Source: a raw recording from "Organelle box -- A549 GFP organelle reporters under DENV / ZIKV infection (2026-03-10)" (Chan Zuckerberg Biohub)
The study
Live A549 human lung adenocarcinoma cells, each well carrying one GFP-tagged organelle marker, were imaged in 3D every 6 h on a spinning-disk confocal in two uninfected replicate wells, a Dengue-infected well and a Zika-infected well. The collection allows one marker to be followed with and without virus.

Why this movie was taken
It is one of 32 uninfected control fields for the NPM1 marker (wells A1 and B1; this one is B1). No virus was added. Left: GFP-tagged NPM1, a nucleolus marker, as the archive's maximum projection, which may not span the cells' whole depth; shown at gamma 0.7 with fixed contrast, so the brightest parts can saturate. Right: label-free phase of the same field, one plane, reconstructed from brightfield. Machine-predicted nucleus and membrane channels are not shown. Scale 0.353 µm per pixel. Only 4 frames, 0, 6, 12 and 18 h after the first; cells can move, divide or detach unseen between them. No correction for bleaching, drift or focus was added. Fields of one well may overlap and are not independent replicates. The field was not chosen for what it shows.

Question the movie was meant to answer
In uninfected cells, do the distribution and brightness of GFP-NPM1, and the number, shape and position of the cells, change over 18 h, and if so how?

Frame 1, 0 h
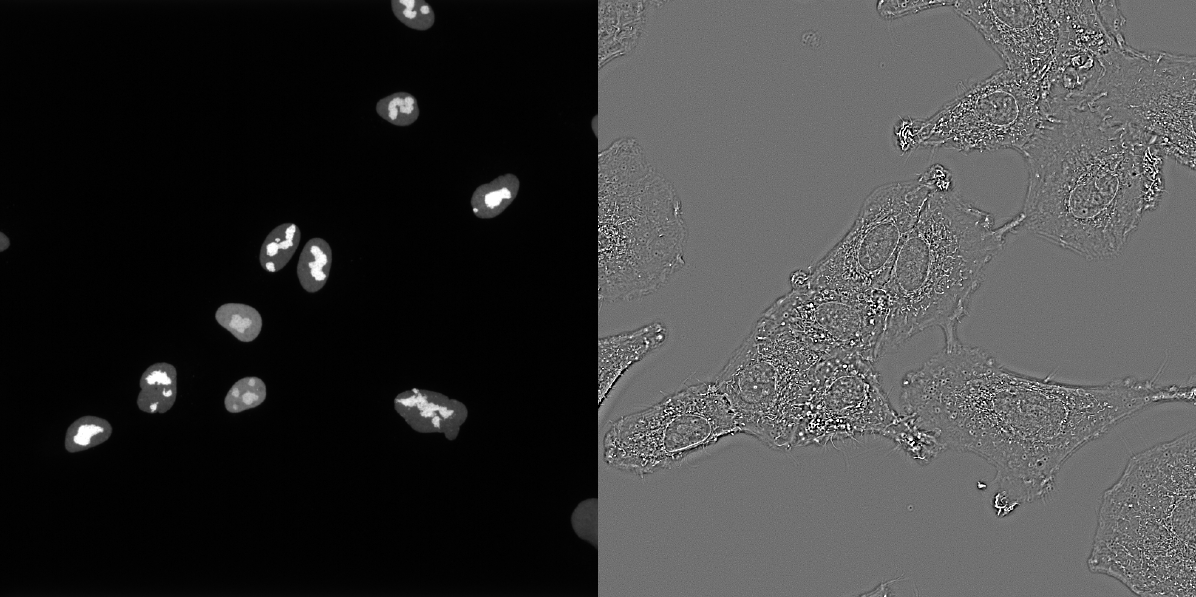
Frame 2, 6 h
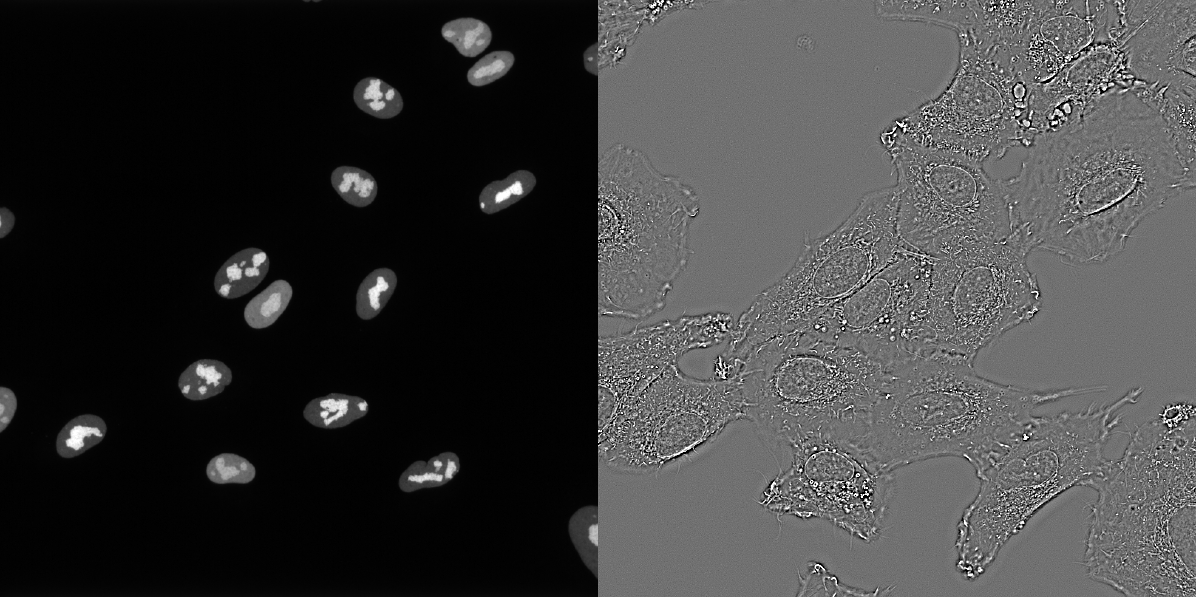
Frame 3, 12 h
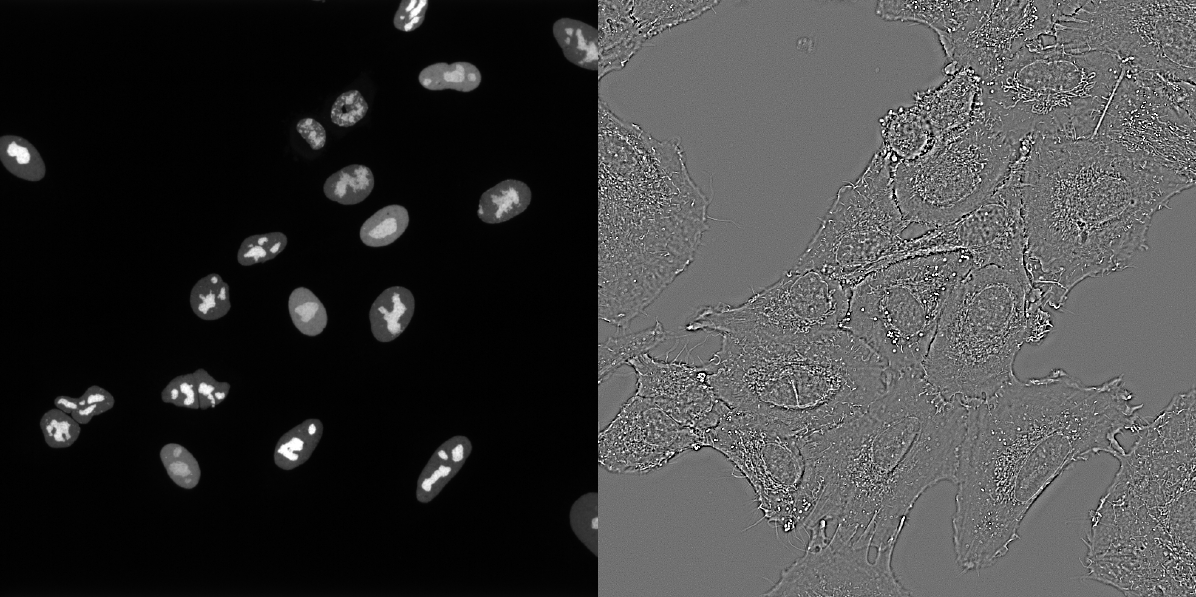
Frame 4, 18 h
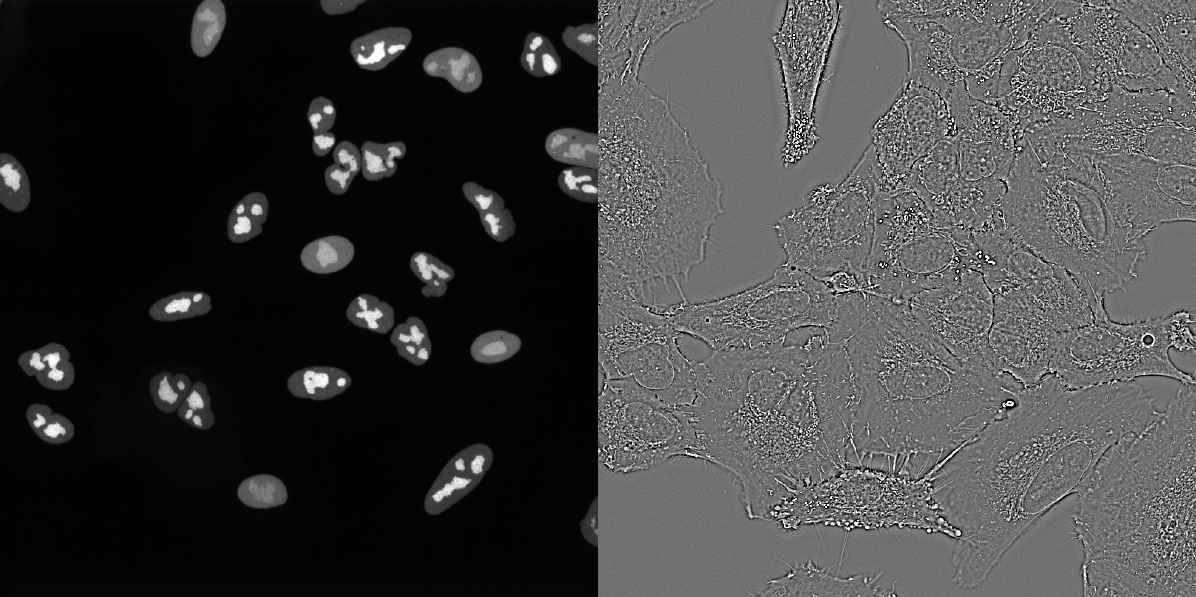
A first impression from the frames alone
A lasting second class of cells keeps NPM1 unusually nucleoplasmic. Seen: some nuclei have dim nucleoli in a bright nucleoplasm, with nucleoli only about twofold above nucleoplasm against roughly four- to sixfold in most others, although whole-nucleus signal is similar. The four seen at 12 h can be matched at 18 h and are still weak. Known: NPM1 enters nucleoli by condensing with rRNA and ribosomal proteins and exchanges with the nucleoplasm. Inference: lower expression alone should dim both pools, so partitioning is probably altered. A subclone with a different tag or tagged allele, impaired oligomerisation, or chronically low rRNA synthesis are all possible. In any virus comparison, a mixture of two classes could pass for an NPM1 stress response.

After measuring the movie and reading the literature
Tagged NPM1 line holds two lasting cell types
About a quarter of the nuclei measured in this uninfected NPM1 reporter line hold the glowing protein only about twice as strongly in the nucleolus as around it, against about five times in the rest; the difference lasts for hours, seems to pass to daughter cells in the few divisions seen, and also occurs in virus wells, so it may be a second version of the tag and not a stress response, though the cause was not tested.

What is not tested comes first: no genotype, total NPM1 stain or second nucleolar marker is available, and the record does not say how this reporter line was made. The two classes are seen; their cause is inferred.

NPM1 normally concentrates in nucleoli. In this uninfected A549 field most nuclei do this strongly, but a minority have pale nucleoli in a bright nucleoplasm. In linear units their nucleolus-to-nucleoplasm ratio is 1.96 against 5.56. Over four uninfected fields in two wells, 60 of 224 nucleus-frames are weak, with peaks at 1.9 and 4.9 and only 8 between 2.3 and 3.4. Total signal and nuclear area are alike, so the GFP is distributed differently and not scarcer. A threshold-free measure agrees, and edge sharpness and simulated blur argue against focus or projection.

The minority is in all five other movies opened, from the first frame and in four wells, with the same ratio (1.87-1.95). Virus is therefore not its cause.

The classes last. Of 127 links between frames, 124 keep class and none goes from weak to main; shuffled classes would give about 51 mismatches. Two of the three exceptions are wrong matches and one is a main-class nucleus with a granular nucleolus. One clear and two probable weak divisions gave weak daughters, and two followed main-class divisions gave main-class daughters. Inheritance is thus suggested by five divisions, not proved.

The first reader inferred altered partitioning and offered a subclone, impaired oligomerisation or low rRNA synthesis. Altered partitioning of the GFP signal is supported; the choice among causes is open. I favour a mixed line whose minority carries a different GFP product (about 70 %). In that class nucleolar and nucleoplasmic signal rise in proportion (slope 0.96, ratio CV 8 %), as for a weakly binding, passively partitioning protein. EGFP-B23.2, a natural shorter form, shows such a mixed location (PMC3902904), and edited populations can hold mutated alleles (PMC11037917). A lasting cell state with an intact reporter keeps about 20 %: nucleolar phase contrast is alike, but weak nuclei have a slightly smaller nucleolar fraction, rounder outline and more phase texture.

What is left as new is modest: an unreported mixture in one public reporter line. Its practical use is clearer. Virus comparisons with this marker should separate the two classes first, because weak nuclei resemble the NPM1 release read as nucleolar stress. Sorting both classes, sequencing the tag and staining total NPM1 would settle the cause.

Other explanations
1. Same reporter, inherited or chronic cell-state difference (low rRNA synthesis, fewer partners, different untagged NPM1): about 20 %. For: lasting; the smaller nucleolar fraction and shape differences above. Against: nucleolus-minus-nucleoplasm phase contrast is alike (7.5 and 7.6, p 0.10; positive in 99-100 % of both), nuclear area alike, weak cells divide. Phase is one plane and does not exclude it.
2. Transient stress or cell-cycle stage: about 5 %. Against: 29 weak links and no weak-to-main switch. Main-class nuclei can dip briefly: one went 3.5 to 2.4 with a granular nucleolus.
3. Higher expression filling the nucleolus: about 3 %. Against: total alike; within the weak class ratio rises slightly with brightness (Spearman +0.26, p 0.04). For: the very bright DENV_7 nuclei have ratios of only 1.5-1.8.
4. Focus, thickness, projection, gamma or saturation: under 2 %.
5. Virus as cause: under 1 %; present in wells A1 and B1 from 0 h.

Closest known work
Nearest: PMC3902904 (opened, passages): in HeLa, EGFP-B23.1 mainly nucleolar, B23.2 in nucleoplasm and nucleolus, B23.3 mainly nucleolar but clearly in nucleoplasm; B23.2 considerably more mobile. Same: GFP-NPM1 forms with different partitioning. Differs: known variants expressed transiently. Left as new: two lasting classes of unknown cause inside one A549 reporter line.
PMC11037917 (opened, passages): split-mNeonGreen tagged iPSCs contain wild-type, indel and mutated-tag alleles, so clonal isolation is advised; NPM1 did not appear in the passages read.
PMC13663732 (opened, passages): tyrosine phosphorylation destabilises the NPM1 pentamer and impairs nucleolar entry under genotoxic stress; a similar look, not an inherited class.
PMC5133708 (abstract only): nucleoplasmic NPM1 as a hallmark of nucleolar stress, with which the weak class could be confused.
PMC5827731 and PMC4786410 (abstracts only): how NPM1 enters nucleoli.
PMC9700324 (opened; little relevant).

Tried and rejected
Correction to my first version: the tracker accepted 127 links, not 136, and 124 kept class, not 133.
Could the processing produce it? A maximum projection that misses depth, gamma, averaging or saturation would have to give two separate groups with equal totals and equal edge sharpness side by side in one frame; the tests make this very unlikely, but no full-depth sum was available, so the absolute ratios are not exact.
Rejected: focus, threshold choice, saturation, expression level, nuclear area. Three main-to-weak links were looked at: two are wrong matches, one is a main nucleus with a granular nucleolus.
Automatic ratios of just-divided cells with cytoplasmic GFP (3.3-4.0 in the uninfected1_0 and uninfected2_11 pairs) put them wrongly in the main class, because the nucleus was taken as nucleolus; a three-level split of these cells did not class them cleanly.
Dropped: nucleoplasm held constant in the main class (correlation near zero in three fields, 0.64-0.92 in three). DENV_7's higher weak fraction (23/47) was not read as a virus effect: one field, already 6/13 at 0 h. The reader's cell-by-cell match of all four weak nuclei from 12 to 18 h was not proved; one of four was linked automatically, and the non-edge count stayed at four.

